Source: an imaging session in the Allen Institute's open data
# A motor cortex neuron that earned water in the pauses between movements

A mouse in this experiment could pull a water spout to its mouth by activating one neuron in its motor cortex. One might expect that neuron to behave like a command, firing when the trial begins and resting afterwards. For most of the session, this one did nearly the opposite. The start of a trial roused a group of its neighbours whose activity went with movement, and the rewarded neuron usually fired only once they had subsided. After the first three minutes it was most active between trials, when the brain was still and firing earned nothing. Because a new trial could not begin until it fell quiet, it held up its own task for 29% of the session.

The mouse still collected water on 57 of 70 trials. The session shows how a respectable score can come from a cell that is tied to the animal's alternation between moving and resting, with no clear lasting gain in control over it.

## The circuit and the task

Layer 2/3 of primary motor cortex is a network of excitatory pyramidal cells that connect to one another and feed the output neurons of layer 5. Here 21 hand-picked excitatory cells at the top of that layer, 125 µm deep, were imaged 19 times a second in a head-fixed female mouse almost a year old. They expressed GCaMP6s, a slow calcium indicator. Activity is given as the percentage by which fluorescence exceeded a cell's baseline, and a "burst" is a sharp rise in that signal, presumably several spikes.

Six minutes of spontaneous activity were followed by 22 minutes of task. Each trial began with the spout withdrawing and a tone. Whenever one cell, the conditioned neuron, exceeded a fixed threshold, the spout stepped closer. If it covered 6 mm within 10 seconds, a lick released water. One good burst could supply most of the journey. The control signal followed the neuron with a lag of about one imaging frame throughout the session. After each trial the rig inserted a pause of 1 to 8 seconds, programmed for blue-light stimulation, and then waited for the neuron to fall quiet.

In a preprint on this task from the same laboratory, mice typically improved over tens of trials, and the conditioned neuron gained more activity than most of its neighbours (Daie and colleagues, bioRxiv, 2026). This mouse's earlier training is not recorded in the available data. Nor were video or pupil measurements available, so body movement is inferred from small displacements of the brain under the microscope, measured about once a second.

## 1. The conditioned neuron stood opposite a movement ensemble before the task began

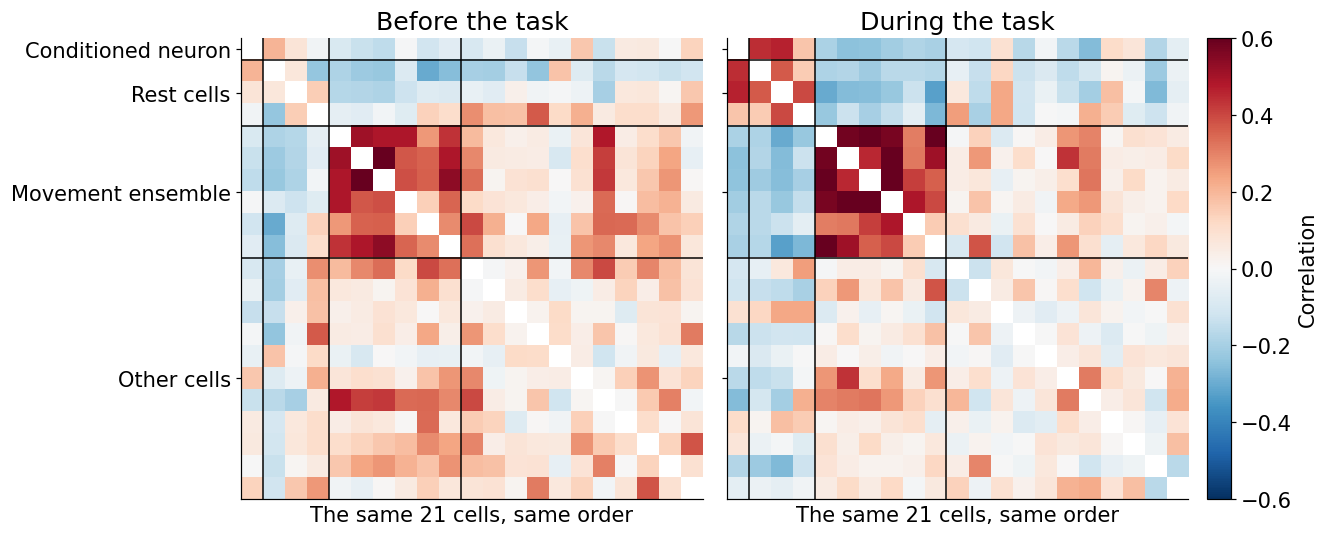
Six of the 21 cells rose and fell together. Their joint activity tracked brain displacement (correlation 0.58), so I call them the movement ensemble, although the movement itself is unknown. All six were among ten cells excited by the start of a trial. They reached half their response 0.4 to 0.9 seconds after the tone. That is slow for a response to the sound or the withdrawing spout, and better suits the animal's reaction to them.

The conditioned neuron leaned the other way. It was more active when the brain was steady (correlation with displacement −0.24), as was a trio of neighbours that I call rest cells.

These groups were identified during the task, which makes the earlier spontaneous period an independent test. The ensemble was already there: its cells correlated at 0.41 on average, against 0.09 for all pairs. The conditioned neuron was already weakly opposed to it (−0.16, p = 0.02 against time-shifted traces), and the opposition reached −0.28 in the task. Across all 210 pairs of cells, the pattern of correlations before the task resembled that during it (0.63).

The rest cells were a much looser group. Their average correlated with the conditioned neuron at only 0.16 beforehand and at 0.50 during the task. That increase need not mean new synapses: they were chosen partly for following the neuron in the task, and a task that alternates activity with idleness will synchronise any cells that prefer idleness. The ensemble, by contrast, probably reflects standing shared input or recurrent connections that the task recruited.

## 2. The neuron came to fire most when it could earn nothing

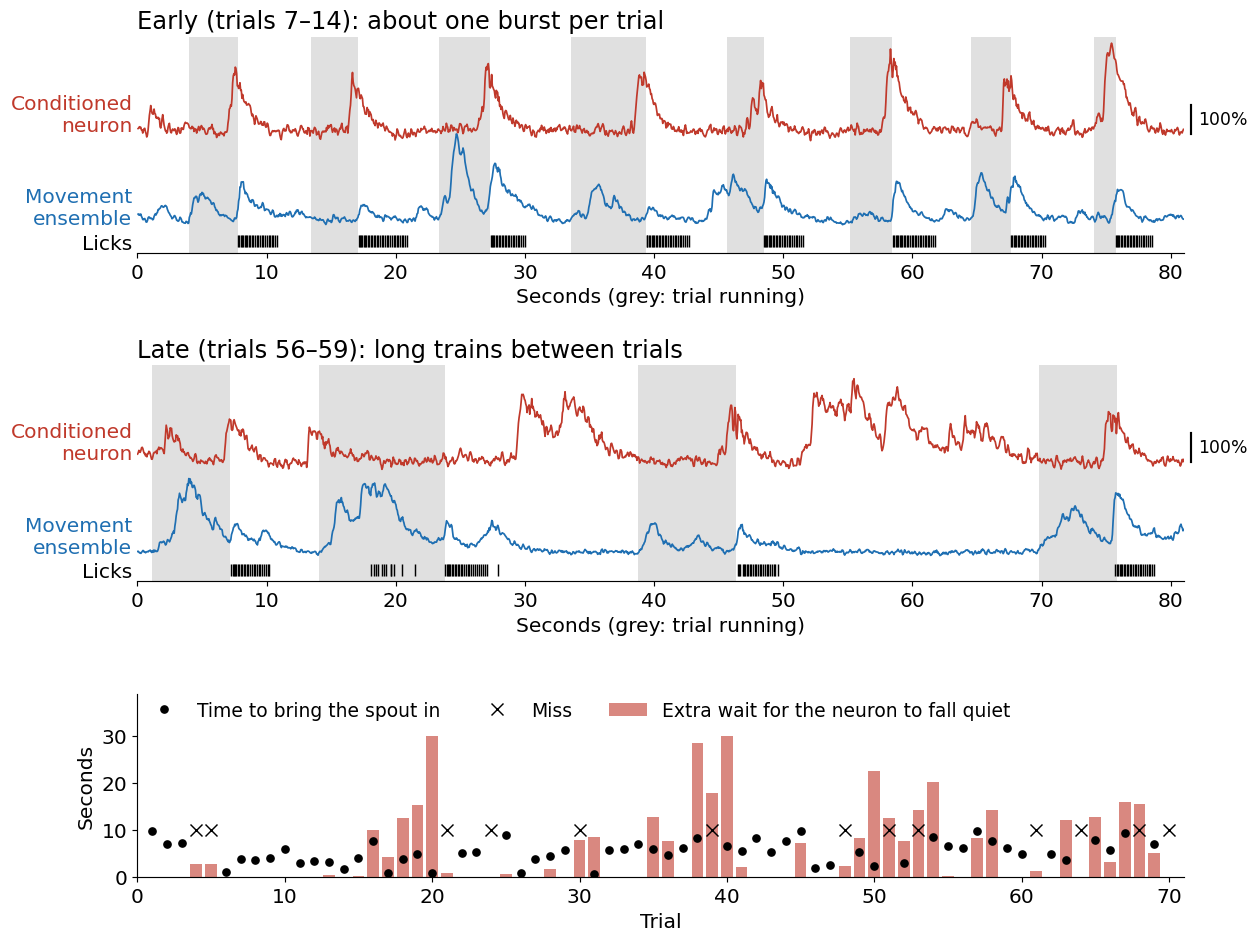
During trials the conditioned neuron produced 9.0 bursts a minute, close to its spontaneous rate of 8.9. Between trials it averaged about 12 a minute and often broke into long trains. Trials filled 32% of the session but contained only 12% of its above-threshold signal. Early on, the pattern was the reverse. In trials 6 to 15 the neuron burst about once per trial, or 16 times a minute, against 3 a minute in the gaps.

The trains stalled the task. In 31 of the 69 gaps between trials, the rig had to wait more than two extra seconds for the neuron to fall quiet, while it burst 18 times a minute. The median stall lasted 12 seconds and the longest 30. Extra waiting added up to 6.3 of the 22 minutes.

Some of this contrast is built into the rules, since a gap lasts as long as the neuron keeps firing and a trial ends soon after it fires. But measurements that the rig ignored also marked the stalls as a distinct state. Brain displacement averaged 0.4 µm, against 1.0 µm in trials. The movement ensemble sat at 13% above baseline, against 82%, and the mouse hardly licked. The simplest reading is that the animal had settled down, and that this neuron tends to fire repeatedly when it does.

## 3. Within trials, bursts came in the ensemble's lulls

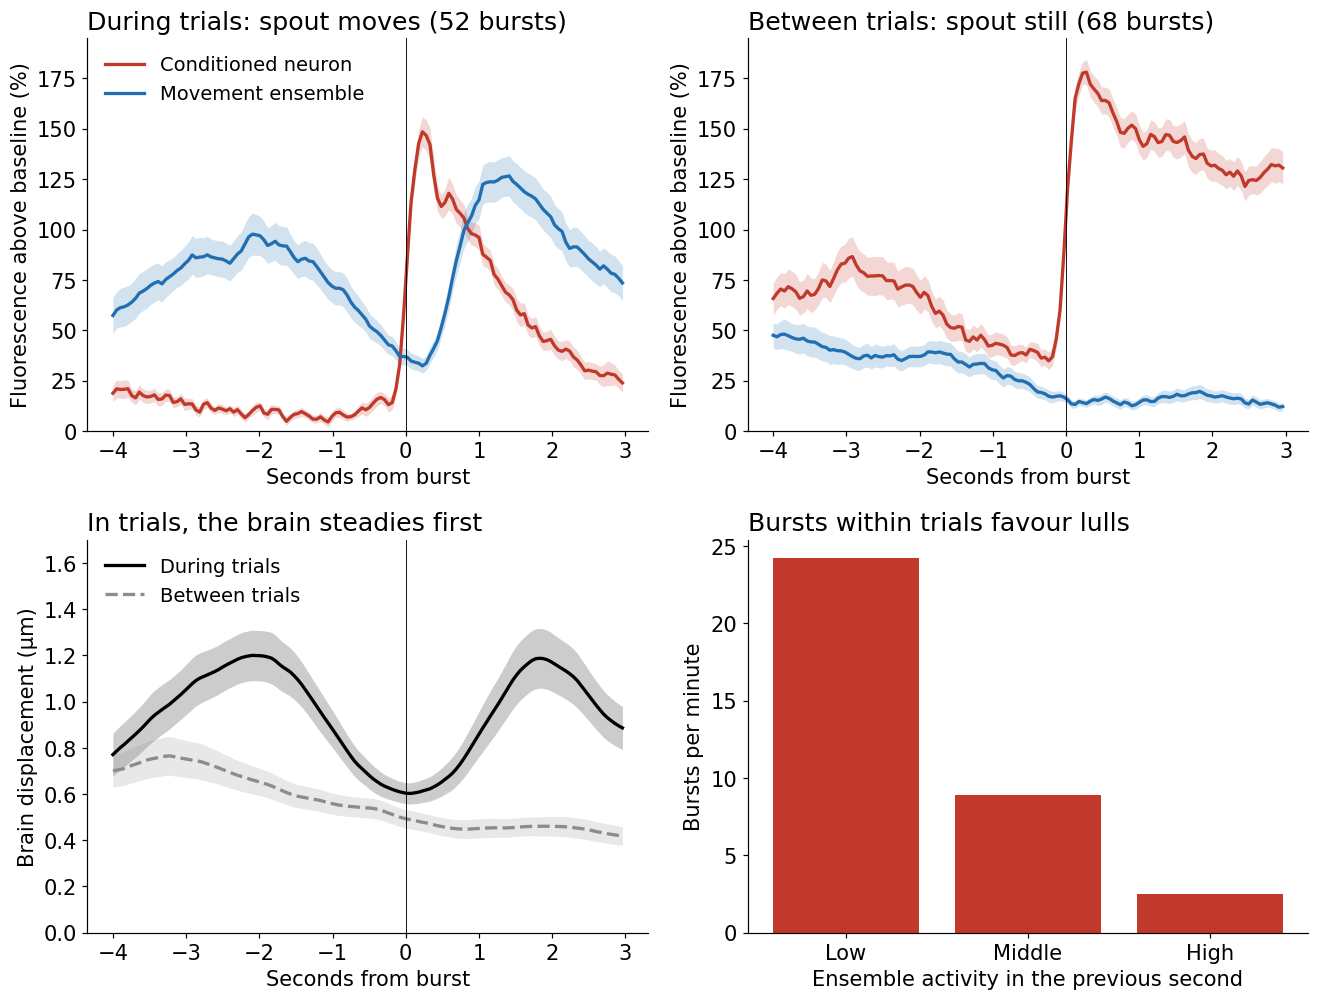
The same opposition operated second by second inside a trial. There were 52 isolated bursts that came at least two seconds after the tone. Ahead of them, the ensemble's signal fell from 91% above baseline, two seconds earlier, to 37% at the burst. Allowing for an indicator decay time of one second, the ensemble's activity in the last second was about a fifth of that at the same moment in other trials (p < 0.001). Each of the six cells showed the lull. The brain steadied too, with a displacement of 0.6 µm against 1.1 µm at matched times.

The ensemble therefore predicted when the neuron would fire. Dividing this later part of the trials into thirds by the ensemble's activity over the previous second, the neuron burst 24 times a minute after the quietest third, 9 times after the middle third and 2.5 times after the busiest. The gradient appeared separately in each half of the session.

A shifting image could make cells brighten and dim in opposition, but that is a poor explanation here. Displacements were about a tenth of a cell's width, the lull began more than a second before the burst, and bursts had the fast rise and slow decay of calcium signals. The neuron's resting brightness barely changed during trials. One rest cell even began to rise during the lull, so the field was not simply darkening.

Two results limit the claim. The size of the ensemble's initial response to the tone did not predict how long a trial would take (rank correlation −0.11), so what mattered was its state at the moment. And before the task, when the ensemble was seldom strongly engaged, the preference was modest: 10 bursts a minute in lulls and 6 outside them.

The ensemble might suppress the neuron through local inhibitory cells, or both might obey an outside signal about movement. There is precedent for the second idea. In layer 5 of mouse motor cortex, movement silences some cells by damping their voltage fluctuations, while exciting others through a drive that depends on noradrenaline (Schiemann and colleagues, Cell Reports, 2015). That study found no change in average firing in eight layer 2/3 cells. The hand-picked cells here show effects of both signs in this layer, but cannot choose between the mechanisms.

## 4. The ensemble answered a burst only when the spout moved

About half a second after a burst in a trial, the ensemble surged back. Its signal rose by 81 percentage points on average, and rose clearly after 42 of the 52 bursts. The first lick followed the burst by a median of 0.9 seconds.

In the gaps between trials the neuron fired while the spout stayed put, although the mouse was also more restful then. After 68 such bursts, with rises of similar size, the ensemble's average change was zero, and it rose clearly after only five. Nor was the surge just the usual end of a lull: 43 lulls within trials that contained no burst were followed by a rise of only 2 points.

The mouse likewise seemed to respond to the spout and not to its neuron. It licked within two seconds of 42 of the 52 bursts in trials. It did so after just one of 49 bursts in the gaps following rewards, although the spout was still within reach.

The likely path from the conditioned neuron to the ensemble thus runs outside the brain. The burst moves the spout, the mouse feels or hears it coming, and the mouse reacts. Recorded licking is not required, since the ensemble also surged after the ten bursts that no lick followed, though the tongue may have reached out and missed. The reaction, and then drinking, may in turn cut the neuron's train short. A second burst followed within three seconds in 10% of cases in trials and in 69% between them.

## 5. Drinking quieted most cells, while two marked its start and its aftermath

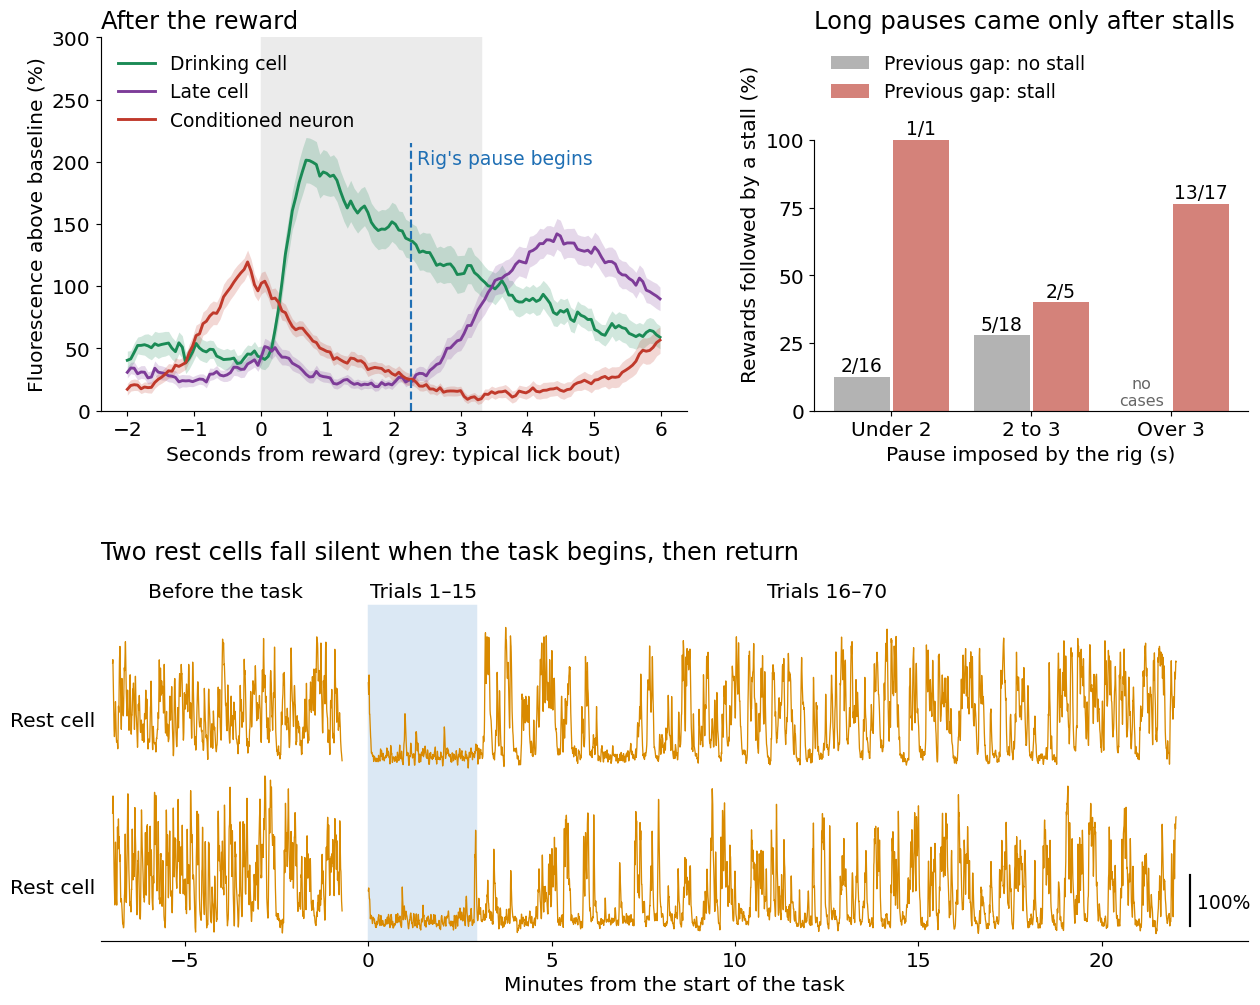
Each reward set off a bout of licking that lasted a median of 3.3 seconds. Two seconds into it, 12 of the 21 cells were reliably below their session average, including the conditioned neuron and all three rest cells. Only two were above it. Vigorous movement of the tongue thus went with low activity in most of this sample, perhaps because these cells are mainly concerned with other parts of the body.

One of the two exceptions was an ensemble cell, still fading from its surge. The other, a drinking cell, switched on a median of 0.3 seconds after the water on 42 of 57 rewards. Its signal rose by 128 points on average and did not rise with 15 bouts of unrewarded licking. It may signal water in the mouth or the movements of ingestion, although the dry bouts were shorter and make an imperfect comparison.

A late cell became active as drinking wound down, on 46 of 57 rewards, a median of 3.3 seconds after the water. On average it looks like a signal to stop licking, but its onset was unrelated to the time of the last lick (rank correlation 0.05). Its average signal began to climb just as the blue-light pause began, always 2.25 seconds after the water. Yet it did not respond to the same pause after the 13 misses, so light alone is an unlikely cause. It may follow something else that comes a few seconds after water, such as swallowing or a change of posture. That is a guess.

## 6. The neuron recovered slowly after drinking, and its stalls came in runs

The conditioned neuron stayed subdued beyond the end of drinking. It burst 2.5 times a minute in the first three seconds after a reward and 4.7 times a minute in the next two. On the 30 occasions when it resumed before the next trial, it did so a median of 5.7 seconds after the water.

That recovery may have raced the rig's pause. After a short pause, the next tone could arrive while the neuron was still subdued. After a long one, its train had usually begun. Stalls followed 3 of 17 rewards with pauses under two seconds, 7 of 23 with pauses of two to three seconds, and 13 of 17 with longer pauses.

However, the rig set each pause in proportion to the previous trial cycle, stall included (correlation 0.98), and all 17 long pauses came after a stall. Stalls followed 70% of stalls but only 26% of prompt restarts. Allowing for the previous stall, pause length had no detectable effect of its own (p = 0.5). The schedule may have made one stall set up the next, but a lingering restful state would produce the same runs.

Nor can the pause be assumed to be an empty delay. The cells dimmed together by about 3% as it began and recovered abruptly as it ended, which suggests that stimulation equipment was switching. The records do not say whether light reached the cortex, or whether two earlier brain injections had made any cells sensitive to it. The neuron's return did not shift with the end of the pause, which argues against light holding it down, but a slower influence on activity between trials remains possible.

## 7. The best performance came while two rest cells were switched off

The first five trials were slow, and two were misses. In the best run, trials 6 to 15, all were rewarded, in a median of 3.5 seconds and at 6.2 rewards a minute. Stopped there, the session would have looked like rapid learning. But in its second half, successful trials took 6.0 seconds and the rate fell to 2.0 rewards a minute, or 3.1 without the extra waiting. The conditioned neuron's signal in the second before reward was 126% above baseline during the good run and 75% in the second half. Its average over the whole task was not reliably higher than its spontaneous level.

Two of the rest cells marked this change of regime. Before the task they were almost continuously active, averaging 93% and 103% above their task baselines. When the task began they fell to 11% and 14% and stayed nearly silent for three minutes, through the slow first trials as well as the good run. They reappeared at about the time of the first long stall, and averaged 87% and 64% in the second half.

This was not only because there was more idle time later: within the trials themselves, their signals grew about four- to fivefold. Drift is also unlikely, as every cell's baseline stayed within 13% of its early value although the field slid about 5 µm. The pair may report a slow state such as alertness, which suppresses them when the task is fresh and releases them as it fades. The mouse had not lost interest in water, since it gave about 26 licks per reward early and 28 late.

The evidence for control over the neuron is weak. Its spontaneous activity, replayed through a model of the spout that reproduced 67 of the 70 real outcomes, would have succeeded on about 59% of trials. The mouse achieved 81%. With only about 22 trials' worth of spontaneous activity, that advantage is borderline. And the neuron's activity in the task, replayed from arbitrary quiet moments, succeeded about 83% of the time, so over the whole session its timing relative to the tone added nothing.

## What this suggests about motor cortex

In this one mouse, 21 upper-layer motor cortex cells included a group active with movement, a looser group active at rest, one cell active in drinking and one just after it. The rewarded cell sided with rest, and 22 minutes of reinforcement did not move it to the other camp. A typical success ran from the tone to a bout of ensemble activity, then to a lull, a burst, the spout's approach and a second bout.

Whether the mouse paused on purpose is unknown. It may have learned that stopping brings water, or it may have kept trying movements and been paid whenever it took a break. If it was the latter, the task posed an awkward problem of credit, because movement both preceded and followed the useful burst while apparently working against it.

Conditioned neurons in this task are chosen for being active yet weakly responsive to the start of a trial (Daie and colleagues, 2026). My guess is that this rule will sometimes select rest-preferring cells like this one, and that a cell's existing relationship to movement helps decide how far it can be trained. Testing that would take many conditioned neurons, with the body on video.

